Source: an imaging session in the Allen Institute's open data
# Neurons in visual cortex signal which picture has just vanished

A mouse watches a photograph flash on and off, and earns water by licking when it is swapped for another. For two thirds of the time the screen is plain grey. In the piece of primary visual cortex (V1) described here, that grey time has its own pattern of activity. About one neuron in eight becomes active after a picture has gone, usually favouring one of the eight pictures. These cells are five times commoner in the deep part of the recorded volume than in the upper part. The ordinary visual response halves when a picture repeats, but theirs barely fades.

Depth organises much else in this circuit: which neurons answer first, which adapt most, which gain from running and which stay silent. The mouse also stopped working halfway through the hour, which helps separate what V1 does regardless from what depends on the task.

## The circuit and the experiment

In the textbook scheme, the thalamus drives layer 4, layer 4 drives layers 2 and 3, and layer 5 carries the result out of the cortex. Here a six-month-old female mouse expressed the fast calcium indicator jGCaMP8s in both excitatory and inhibitory neurons. The indicator was tethered to ribosomes, which keeps it in cell bodies. Eight stacked planes, each 400 µm square, were imaged about 11 times a second and yielded 3,255 neurons.

The planes lay at nominal depths of 31 to 268 µm. These figures probably understate the true depths. The top plane had the sparse cells of layer 1, the 70 µm plane was already packed, and the deepest held noticeably large cell bodies. Layer names below are therefore interpretations, and "deep" means deep within this volume.

The mouse was at the training stage that introduces natural images. Each image appeared for 250 ms, followed by 500 ms of grey, and repeated until it changed, which happened 261 times, 16 of them with free water. Five minutes of grey came before and after the task, and then a 30-second film played ten times. The head-fixed mouse was free to run on a disc and mostly did.

Activity is given either as the percentage rise in fluorescence or as the rate of transients, sharp calcium rises that probably mark bursts of spikes. All measurements come from this one session in one animal.

## 1. Gap cells carry a second code for the image

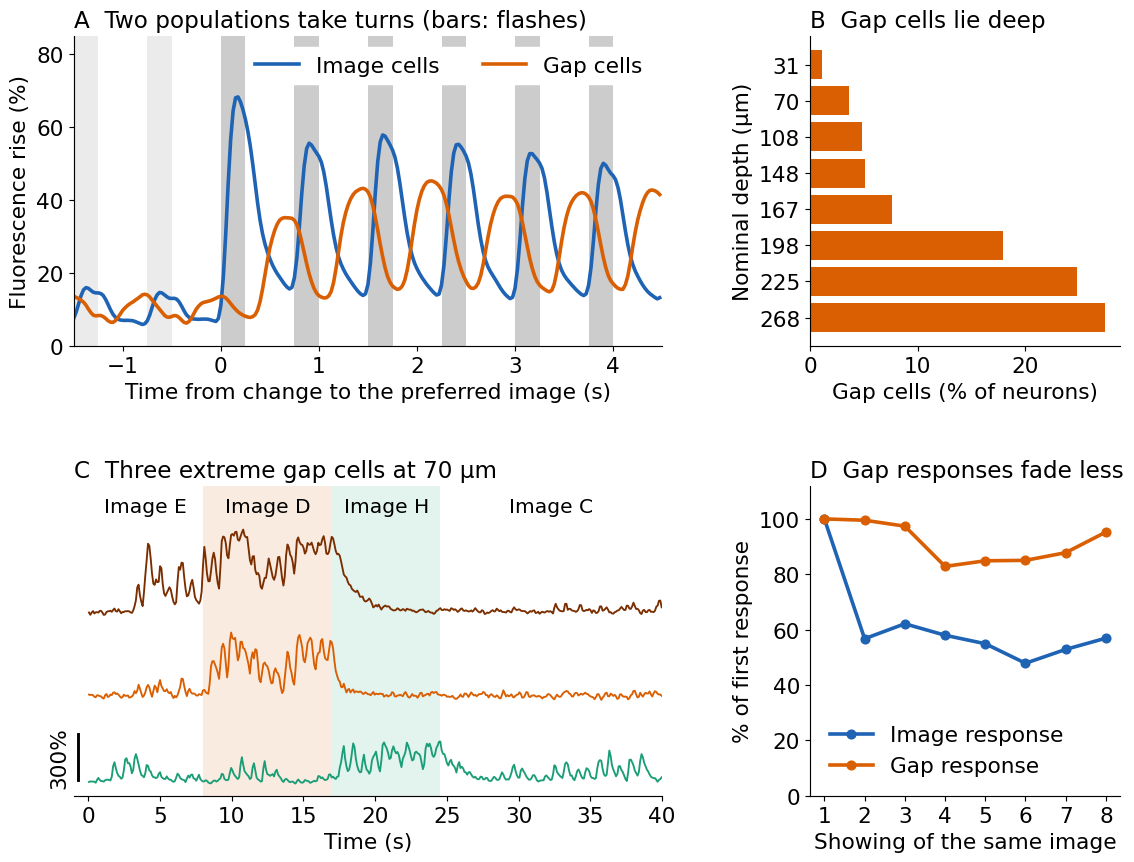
Half of the neurons were driven by at least one image while it was on the screen. A set of 413 neurons, 13% of the total, did something else. Their calcium rose during the grey gap, and rose more after some images than after others. Of these gap cells, 83% singled out one image, though about half also rose after others. Every image had its own group. No cell qualified when the image labels were shuffled.

The two kinds of response alternate (panel A). The calcium of gap cells reached half its peak about 220 ms after the image vanished and stayed high until the next flash. On trials not used to identify them, the clearest gap cells produced 28 transients per minute after their preferred image, 7.5 after other images and 4 on a long grey screen. They were therefore doing more than returning to a resting rate.

Gap cells made up 4.5% of neurons at 70–148 µm and 23% at 198–268 µm (panel B). The difference held among cells with equally noisy signals. The rise came from the cell bodies and not from the surrounding tissue. It persisted after the mouse quit, and at about half strength when it stood still.

Across the population, transients identified the image 99% of the time during the flash. They still did so 80% of the time 200–400 ms into the gap, against a chance level of 12.5%. Yet a readout trained on the flash fell to chance in the gap. A more inclusive estimate of spiking gave about 30% for that transfer, against 94% for a readout trained on the gap itself. The gap pattern is thus largely a new pattern. It does not need a dedicated cell class, since half of the gap cells responded in the ordinary way to some other image.

Late, stimulus-specific activity after a flash is known in mouse V1 (Funayama and colleagues, 2015). My guess is that these cells are seeing a negative afterimage, or rebounding from inhibition. To a visual pathway that has just adapted to a picture, plain grey resembles that picture with its contrast reversed. In keeping with this, gap cells were quieter during their preferred image than during others, at 1.8 against 4.8 transients per minute.

## 2. The gap signal survives repetition, but is short-lived

An image's second showing evoked only 57% of the first response, and the fifth to eighth showings evoked 53%. The gap response was at 100% on the second showing and 88% on the fifth to eighth (panel D above). Other ways of choosing the cells put that last figure between 65% and 107%, always above the image response.

Each flash had to renew the signal. When the picture changed, gap cells belonging to the old image fell from 23 transients per minute to 7 in the very next gap, close to their background of 6. The new picture need not have erased anything. After the session's final flash, the one occasion when no picture followed, the signal died away by itself in about a second.

A record of the last picture that spans the gap is just what this task calls for. Even so, the session gives no evidence that the mouse used it. The gap signal was not reliably stronger before detected changes than before missed ones, and it continued after the mouse lost interest. Earlier work on this task found that depressing synapses explain behaviour and neural responses better than persistent firing does (Hu and colleagues, 2021). Gap cells show that image-specific activity is available during the delay, but it may be a by-product of vision.

## 3. Three superficial cells take gap firing to an extreme

Gap cells were rare at 70 µm, yet three of them were among the most active neurons in the whole volume (panel C above). After their preferred image, their fluorescence averaged 235%, 292% and 347% above baseline, against 28% for the median gap cell. They exceeded 100% in more than nine of every ten such gaps. Their calcium fell only part of the way during each flash, so it stayed high for as long as the picture kept repeating. Two of them, 100 µm apart, preferred the same image and waxed and waned together, with a correlation of 0.72. One of that pair also responded to the image's onset.

Inhibitory neurons that express the peptide VIP are known to ramp up between familiar images (Garrett and colleagues, 2020). Only 26 neurons here rose after six or more of the eight images, and two of the three extreme cells did so. Their preference was thus one of degree, with calcium at least six times higher after the favoured image than after the others on average. They could be VIP cells with a strong image preference or unusually excitable pyramidal cells, and this recording cannot tell which.

## 4. Visual signals arrive in two fast tiers with a slow band between

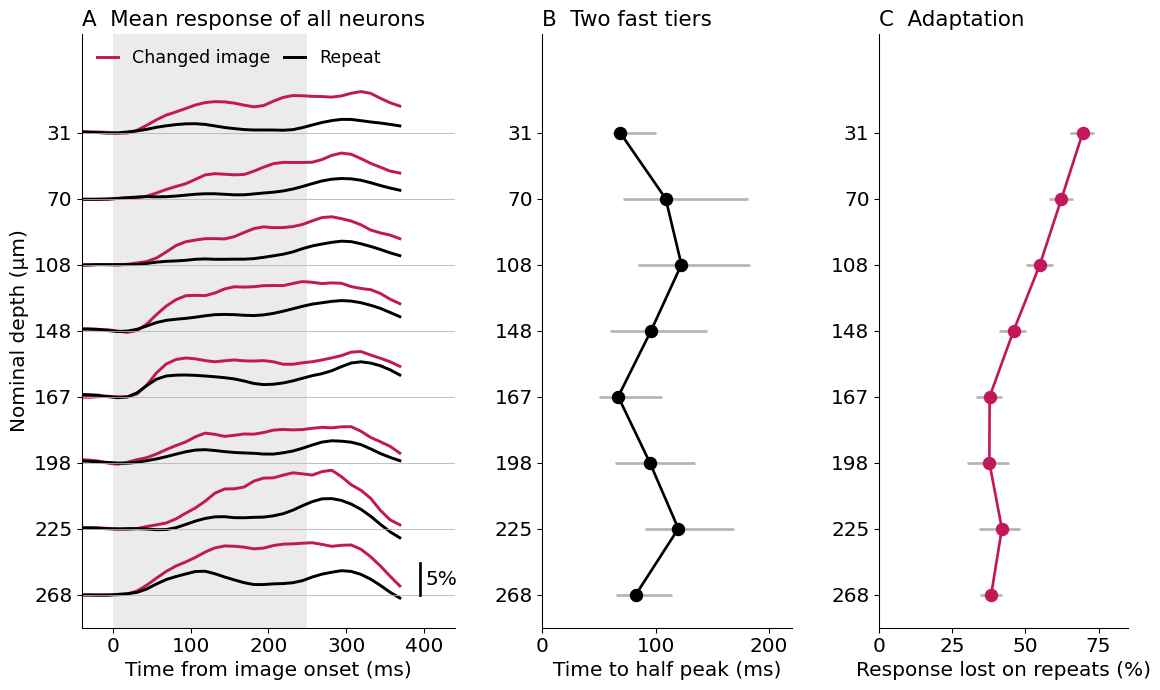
Response speed did not change smoothly with depth (panel B, medians and the middle half of cells). Driven neurons at 167 µm reached half their peak 67 ms after a repeated image appeared. Those above were slower, taking 96 ms at 148 µm and 109–123 ms at 70–108 µm, although the strongly driven cells there lagged less. Those below also slowed, to 95 ms at 198 µm and 120 ms at 225 µm. Then the deepest plane was fast again, at 82 ms. Its cell bodies were also larger, 12.4 µm across against about 10.5 µm in the planes just above. The few driven cells in the top plane were fast too, at 69 ms, but there were only 15 of them.

The order in which the planes were scanned does not explain this. Small movements of the brain reach all planes at once, and they confirmed the planes' relative timing to within 7 ms.

In rat somatosensory cortex, the thalamus drives deep neurons directly, in parallel with layer 4 (Constantinople and Bruno, 2013). The same arrangement would explain this profile. On that reading, the 167 µm plane is layer 4, the slow band beneath it includes upper layer 5, and the large fast cells are layer 5 neurons with their own thalamic input. This is a guess, and the nominal depths are too shallow for it. Cell size supports only its last step, since the slow band's small, crowded cells would equally suit layer 4.

## 5. Repetition costs the upper layers most

A repeated image lost 38–42% of its initial effect in the four deeper planes (panel C above). The loss grew steadily toward the surface: 46% at 148 µm, 55% at 108 µm, 62% at 70 µm and 70% at 31 µm. Most of it occurred between the first and second showing. These figures come from changes that drew no licks, but the gradient was similar while the mouse worked. Overall, 31% of neurons responded significantly more to an image's first showing than to its last, and fewer than 1% did the reverse.

Averaged over all neurons at 70–108 µm, the early response nearly vanished on repeats, leaving a late hump (panel A). That average mixes driven cells with suppressed ones, however. In the cells there that responded strongly to a change, the early and late parts shrank alike, and half peak came at about 65 ms either way. Repetition weakened these neurons' responses without delaying them.

The loss was largely specific to the picture. A neuron driven by both the old and the new image responded to the new one about 10% less than it did after other predecessors. When the old image was the stronger of the two, the cost was 20–25%, still only half that of a true repeat. General fatigue of the neuron can therefore explain only part of the loss. Depression of the particular synapses that each image uses is a likely mechanism for the rest, and it would compound at each relay toward the surface.

## 6. Running lifts one band most and redistributes activity above it

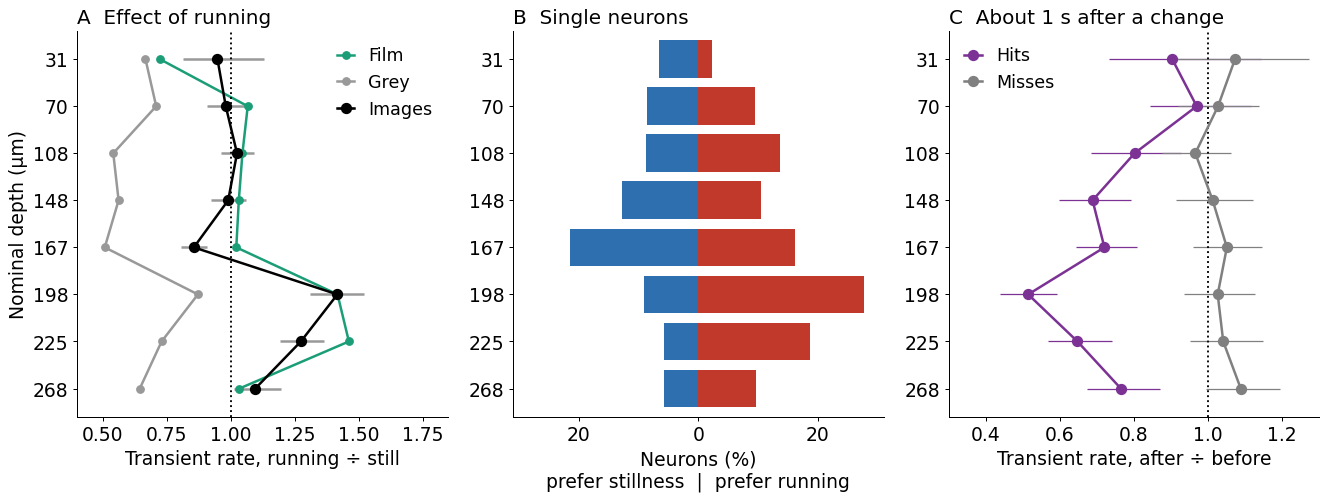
After quitting the task, the mouse alternated between sprints and pauses while the images continued. Running raised the transient rate by 42% at 198 µm and by 27% at 225 µm, but by only 10% at 268 µm (panel A). It changed the total little at 70–148 µm and lowered it slightly at 167 µm. Leaving out the moments of starting and stopping raised all these gains, to about 25% at 70–148 µm, 7% at 167 µm and 45–65% in the band. The film picked out the same band, with gains of 42% and 46%, but these rest on half a minute of stillness and halved when like scenes were compared. At 198 µm, 28% of neurons preferred running. One plane higher, the larger group, 21%, preferred stillness (panel B).

The small net change in the upper layers hides a shift in timing. Running raised their rate during the flash by about 40% and cut it during the gap by about 20%. Their activity became more tightly tied to the stimulus.

Running was not simply excitatory. On the long grey screen, rates were a third lower during running than during pauses. That comparison rests on only 40 seconds of stillness. Activity also roughly doubled around the start of each run, which may inflate the rate in short pauses.

Most planes went quieter when the mouse earned a reward, and the same band most of all (panel C). About a second after a detected change, its rate was down 41%, against 20–30% in the other planes from 108 µm down and almost nothing at 70 µm. This resembles a reward signal, but spontaneous stops with no licking or water produced a 33% drop in the band. The brain also shifted as the mouse braked and licked, dimming some cells and brightening others. Among cells that brightened, the drop was 27% at most. Stopping and tissue movement can therefore account for most of the dip. The band's gain during running appeared in both groups of cells, though tissue movement may affect its size.

Cholinergic axons in V1 signal locomotion, and stimulating them enhances responses in layer 5 but not in layers 2 and 3 (Yogesh and Keller, 2024). Acetylcholine could cause the band's gain, but the deepest plane, the best candidate for layer 5, gained little. Pupil size was not available, so running and arousal remain confounded.

## 7. V1 registers the changes that the mouse misses

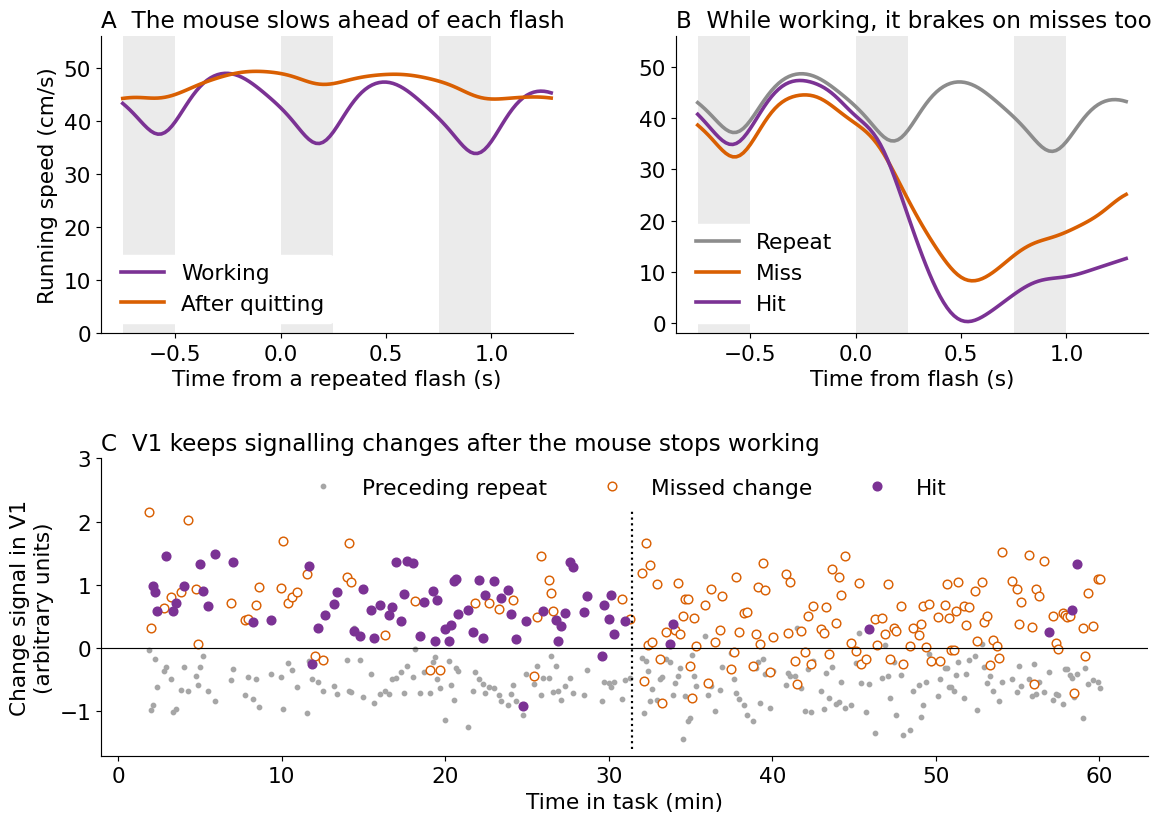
For the first 31 minutes the mouse caught 64% of changes, while starting to lick at 12% of repeats. Then, having drunk about half a millilitre, it largely stopped and caught only 4%.

While it worked, its running followed the rhythm of the display (panel A). It began slowing about 270 ms before each flash, dropped from 49 to 36 cm/s, and sped up again once the picture proved to be a repeat. After it quit, this rhythm shrank to about a fifth. The mouse seems to have prepared to stop at every flash, then cancelled the stop.

Many of its misses were not failures to see. Its typical lick came at 600 ms, close to the 750 ms deadline, and 17 of the 40 misses in the working period were followed by a late lick. It braked to below half speed on 70% of those misses that began at a run, against 5% of repeats (panel B).

V1 told the same story (panel C). Within 240 ms of image onset, the population distinguished a change from the preceding repeat with 91% accuracy on held-out trials. It flagged 96% of hits and 88% of the working period's misses, and the average signal was no weaker on those misses. After the mouse quit, V1 still flagged 87% of missed changes during running, but only 56% during stillness, when the signal shrank to about two thirds. Locomotor state thus mattered more to the signal than whether the mouse answered.

The mouse's success ranged from 21% to 100% across the eight images, but bore no clear relation to how strongly each image drove this patch of cortex. At this stage of training, performance was probably limited downstream, by the speed and willingness of the response.

## 8. Neurons that respond to nothing are few and superficial

Judged by repeats of the eight images, half of the neurons were not driven: 75% at 70 µm and 30% at 268 µm. Part of that difference is adaptation, since at 70 µm first showings drove three times as many cells as last showings. Once suppression and image preferences in the gap were counted, only 16% were indifferent to the images. The film engaged two thirds of that remainder, and 89% of all neurons.

That left 175 neurons, about 5%, with no detectable response to images or film, or 3% by a more lenient test. The 175 made up 34% of the top plane, 13% at 70 µm and under 1% from 198 µm down. Their signals were no noisier than those of other cells. They were just quiet, with a median of 0.5 transients per minute against 2.9. Only 9% were detectably modulated by running, but modulation is hard to detect in any cell this quiet.

Sparse firing in the upper layers is well known, and some of these cells probably need features that were never shown. Those in layer 1 are presumably interneurons, whose spikes may produce little calcium signal. Neurons that never fired could have escaped detection altogether, so the silent fraction may be larger.

## What this adds up to

In this mouse, the upper and deeper parts of one patch of cortex treated the same pictures differently. The upper neurons were sparse in their responses and strongly adapting, so they emphasised the moment of change. The deeper neurons were more widely responsive and more faithful to repeats. Between them they represented the picture twice, once while it was present and again, largely through other cells, just after it had gone. Whether that second representation is a passive afterimage or something training has shaped remains open. Showing contrast-reversed pictures, or recording the same cells before training, would help decide.

